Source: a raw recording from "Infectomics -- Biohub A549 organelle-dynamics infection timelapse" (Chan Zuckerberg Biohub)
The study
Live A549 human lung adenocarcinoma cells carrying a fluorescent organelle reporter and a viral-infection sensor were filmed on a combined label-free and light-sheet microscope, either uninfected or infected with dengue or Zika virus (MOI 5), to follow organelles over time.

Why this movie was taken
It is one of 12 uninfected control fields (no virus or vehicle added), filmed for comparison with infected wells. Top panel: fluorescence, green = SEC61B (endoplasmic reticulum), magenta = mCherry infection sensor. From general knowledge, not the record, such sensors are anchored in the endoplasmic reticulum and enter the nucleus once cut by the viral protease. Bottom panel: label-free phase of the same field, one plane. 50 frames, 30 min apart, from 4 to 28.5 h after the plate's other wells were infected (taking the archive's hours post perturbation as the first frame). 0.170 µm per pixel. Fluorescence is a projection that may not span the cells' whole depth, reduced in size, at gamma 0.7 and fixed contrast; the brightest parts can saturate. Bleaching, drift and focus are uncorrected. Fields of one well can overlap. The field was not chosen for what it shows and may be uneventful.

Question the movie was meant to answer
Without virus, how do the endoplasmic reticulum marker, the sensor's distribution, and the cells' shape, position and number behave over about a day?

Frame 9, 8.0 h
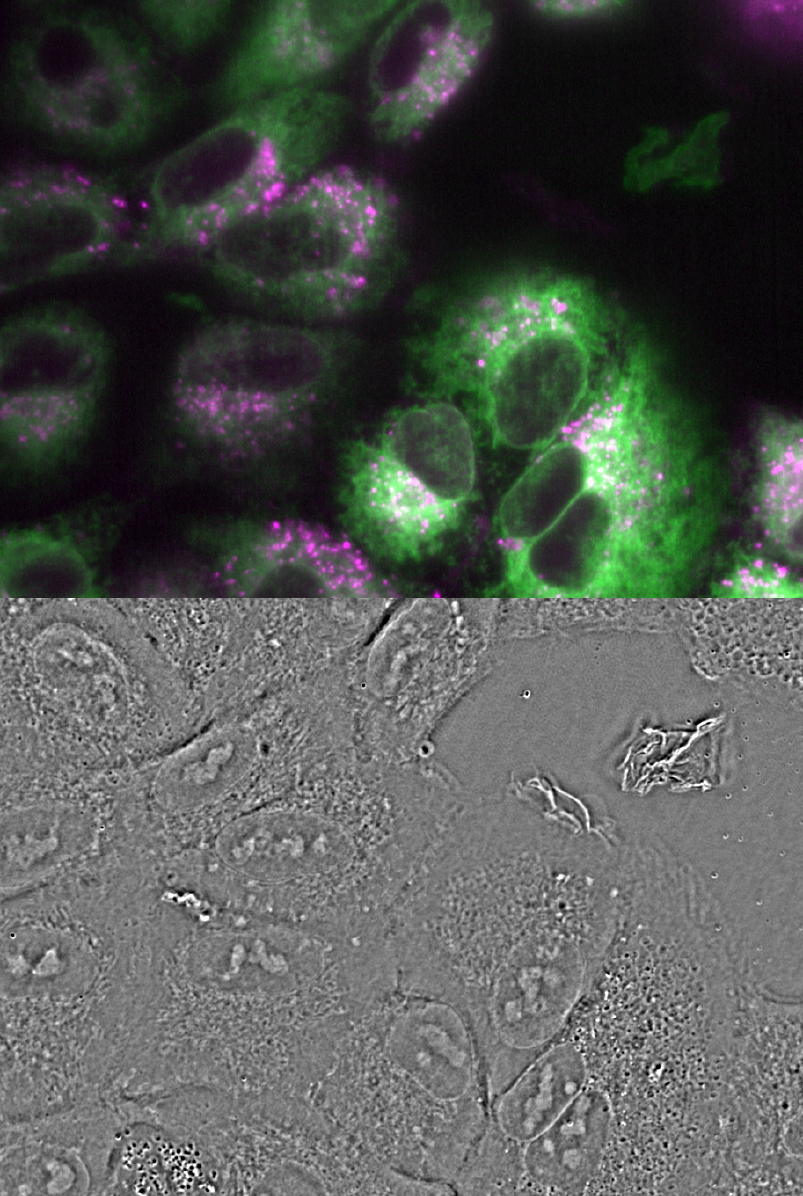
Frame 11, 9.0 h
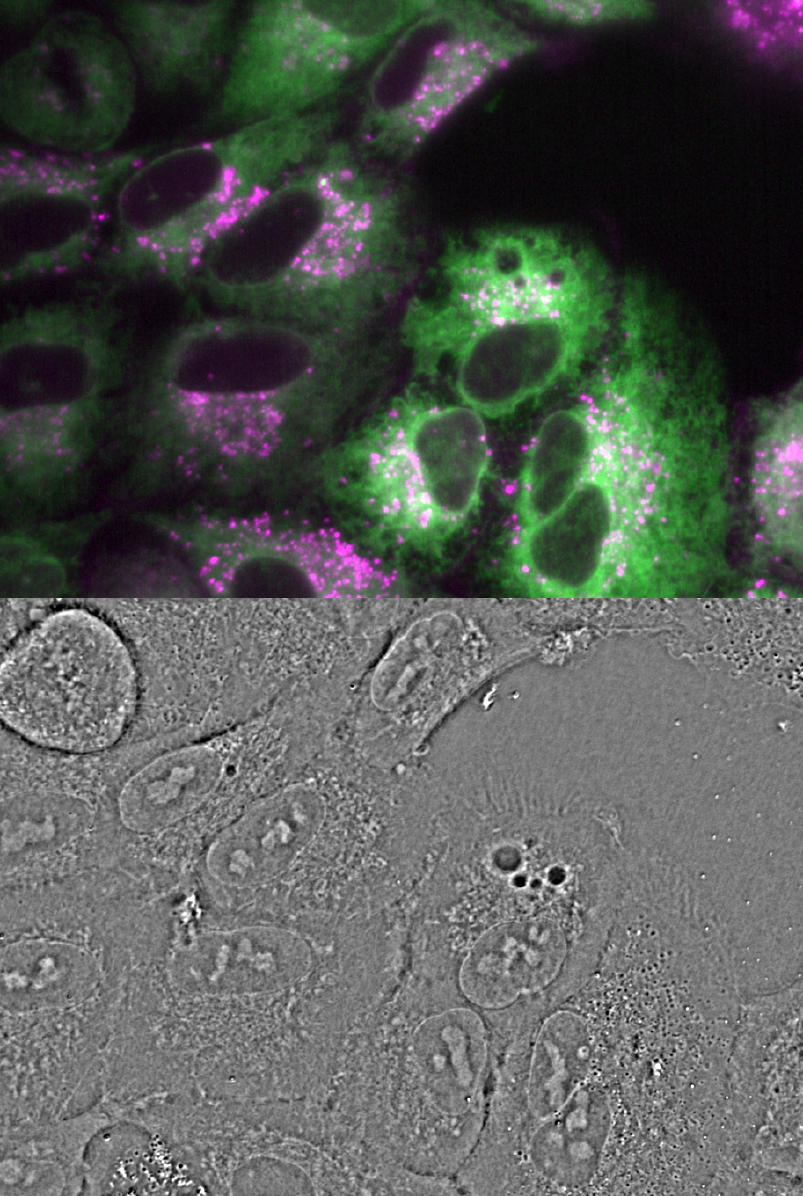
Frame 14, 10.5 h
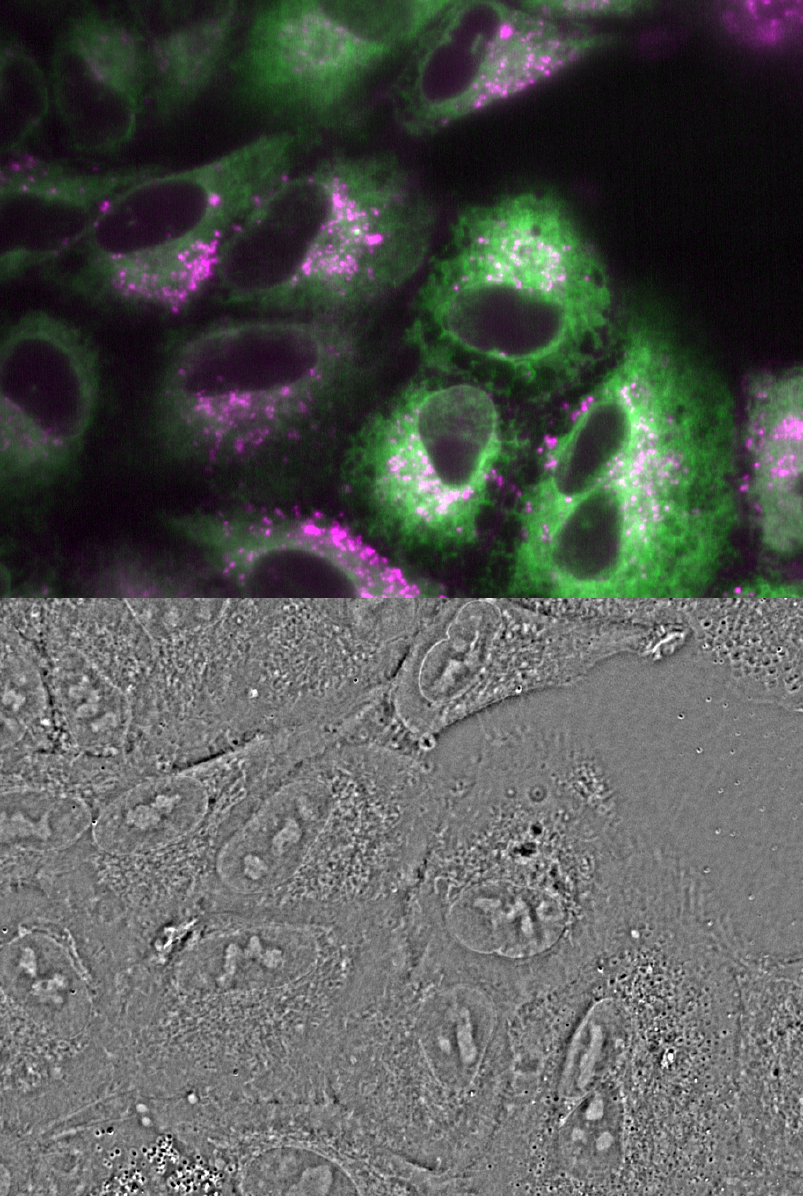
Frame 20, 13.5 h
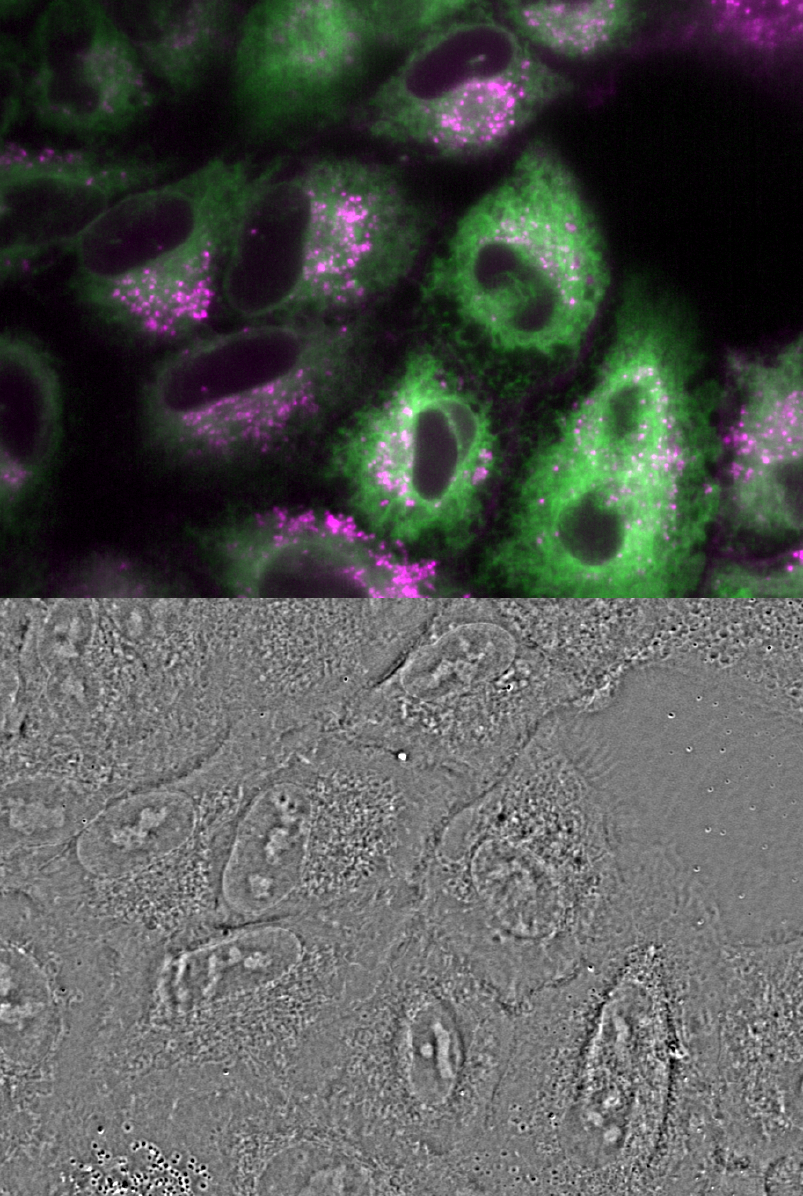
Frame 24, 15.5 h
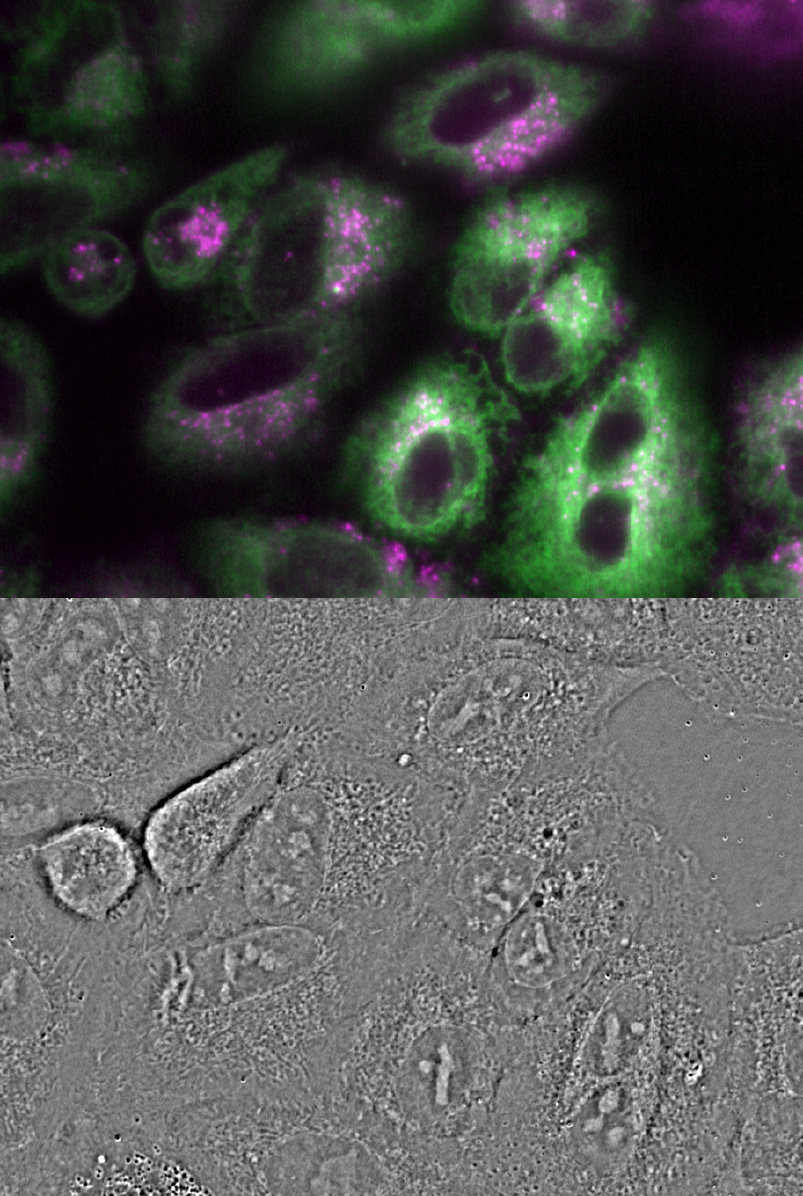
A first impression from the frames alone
The probably binucleate cell reverses its polarity: nuclei start at the inner edge with ER spread toward the gap, and end at the outer edge with ER spread into the sheet. Seen: up to about 9-10 h the two nuclei lie on the cell's inner side, and the broad SEC61B sheet and most sensor puncta extend toward the gap and the right. At 13-18.5 h the nuclei are central. By 20-21.5 h, and until the end, they lie end to end against the right-hand neighbour while broad ER fills the opposite side. Over the same hours the neighbour takes up the space on the right. Inference: loss of free edge on one side may make the cell withdraw there and spread inward, with the nuclear pair moved as a unit. The notes record the nuclei moving but not the inversion of the whole cell. It would be contact-driven repolarization of a cell with two nuclei.

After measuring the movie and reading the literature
Two-nucleus cell turns back to front
In one cell of an uninfected lung cancer culture, two nuclei slowly crossed from the inner edge to the opposite edge, beside a neighbour that had filled the open space, while most of the cytoplasm shifted to the other side; why this happened was not tested.

Untested first: contact as the cause. There is one such cell, no cell without contact to compare, no membrane or polarity marker, and 0 of 4 other uninfected fields showed the same thing by eye.

What was seen is real. At 4 h a bright SEC61B cell at the edge of an open gap carries two nuclei along its inner side, and a broad ER sheet full of granules reaches into the gap. At the end the same nuclei lie end to end against the right-hand neighbour, and the sheet fills the opposite side. Measured inside the cell, so that stage movement cancels, the pair goes from 0.21 of the way across to 0.50 at 13.5 h and 0.86 at the end; ER signal on the outer side of the nuclei falls from 0.82 to 0.15.

Could the projection have made this? Focus is erratic, and at poor frames the thin sheet disappears; ER fraction even rises to 0.36 at 22 h. But frames showing the sheet exist at both ends, and the label-free panel agrees: a refractile speck riding with the cell begins 20 µm to the right of the upper nucleus, passes over it at 19-20 h and ends about 22 µm to its left. Granular texture changes side too.

The wording needs correcting. Each visible edge varied by about 6 µm (width 37-48 µm) while the nuclei moved about 29 µm, so the event is mainly nuclear passage across the cell. The pair is not rigid, and sensor puncta change side later than ER. One ER outline around both nuclei at 16.5-17.5 h makes a single binucleate cell likely. The cell's lower part is out of frame.

The neighbour arrives at 5-6 h and a continuous border exists by about 9 h, before most of the travel, and the nuclei finish along it. Against contact: a small shift comes earlier, the fastest phase comes about 10 h later, and the upper tip still faces the gap. Contact inhibition in neural crest takes about half an hour and separates cells. Wandering of nuclear offset or crowding could give the same result.

The record has no paper. The nearest opened work shows rearward nuclear movement with ER redistribution at wound edges, and reorientation of the nucleus-Golgi axis to a new active side. What is left is a single case in a two-nucleus cell. Tracking many gap-edge cells with and without later contact would decide.

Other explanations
1) Spontaneous wandering or rotation of nuclear offset, unrelated to contact (about 0.35). For: gradual, begins before mid-height contact, and other cells shift offset partly. Against: ends exactly at the new contact, and spans most of the cell. 2) Pushing or space-filling by other neighbours, such as the upper cell that divides at about 14 h (about 0.2). For: timing overlaps the nuclei becoming central. Against: this cell's inner edge is not driven outward, and it ends by occupying more inner space. 3) The inner ER sheet belongs to another cell (about 0.05). For: no membrane label, lower part out of frame. Against: the sheet grows continuously from perinuclear ER between f20 and f41, the dark border to the left neighbour is kept, no extra nucleus appears in it. 4) Projection or focus (about 0.03): a limited-depth projection does hide the thin sheet at f7, 26-29, 36-40 and 44 and biases ER fractions there. Against: frames 1, 11, 31, 43 and 47 show the thin sheet and disagree in side, and phase nucleoli, granules and speck change side too. Early saturation would lower the early right-hand fraction, so it works against the reported change. No time averaging was used, and the crop only hides the lower part. 5) Stage drift: cannot change within-cell ratios.

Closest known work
Nearest opened: PMC9120458 (passages). Wound-edge fibroblasts move the nucleus rearward while ER accumulates around it. Same: nucleus and ER distribution change together. Differs: LPA-driven, about 2 h, single nuclei, no later reversal in the passages read. PMC8963884 (passages): the nucleus-Golgi axis of RPE1 cells reorients toward a new active side within about 3 h. Same: internal axis follows a new side. Differs: optogenetic trigger, no contact, no ER readout. PMC3773336 (passages): contact inhibition of locomotion in neural crest, complete repolarisation and separation by about 30 min. Same: polarity reverses after collision. Differs: much faster, and cells separate. PMC7195445 (abstract only): frontally biased ER in migrating cells. PMC2712957 (classical cadherins and nucleus position, from memory) was not in the open collection and stays an untested lead. Left as new: only the single example, in a cell with two nuclei, of a slow inversion while staying in contact.

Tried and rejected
Blockwise phase correlation for drift failed (cell motion dominated, NaN in the later frames). The bottom-left granular patch moves by itself (x about 123, 72, 114 within its crop) and was rejected as a fiducial. Gap-particle registration is usable only to about f26. Automatic search for the right border fails when the nuclei reach it (f41-42, 46-47), so late edges rest partly on hand reading of phase. Speck tracking has a suspect position at f26. Dengue movies were not opened because they do not bear on contact. Not done: tracking of nuclear offset in many control cells, which is the missing baseline for wandering.

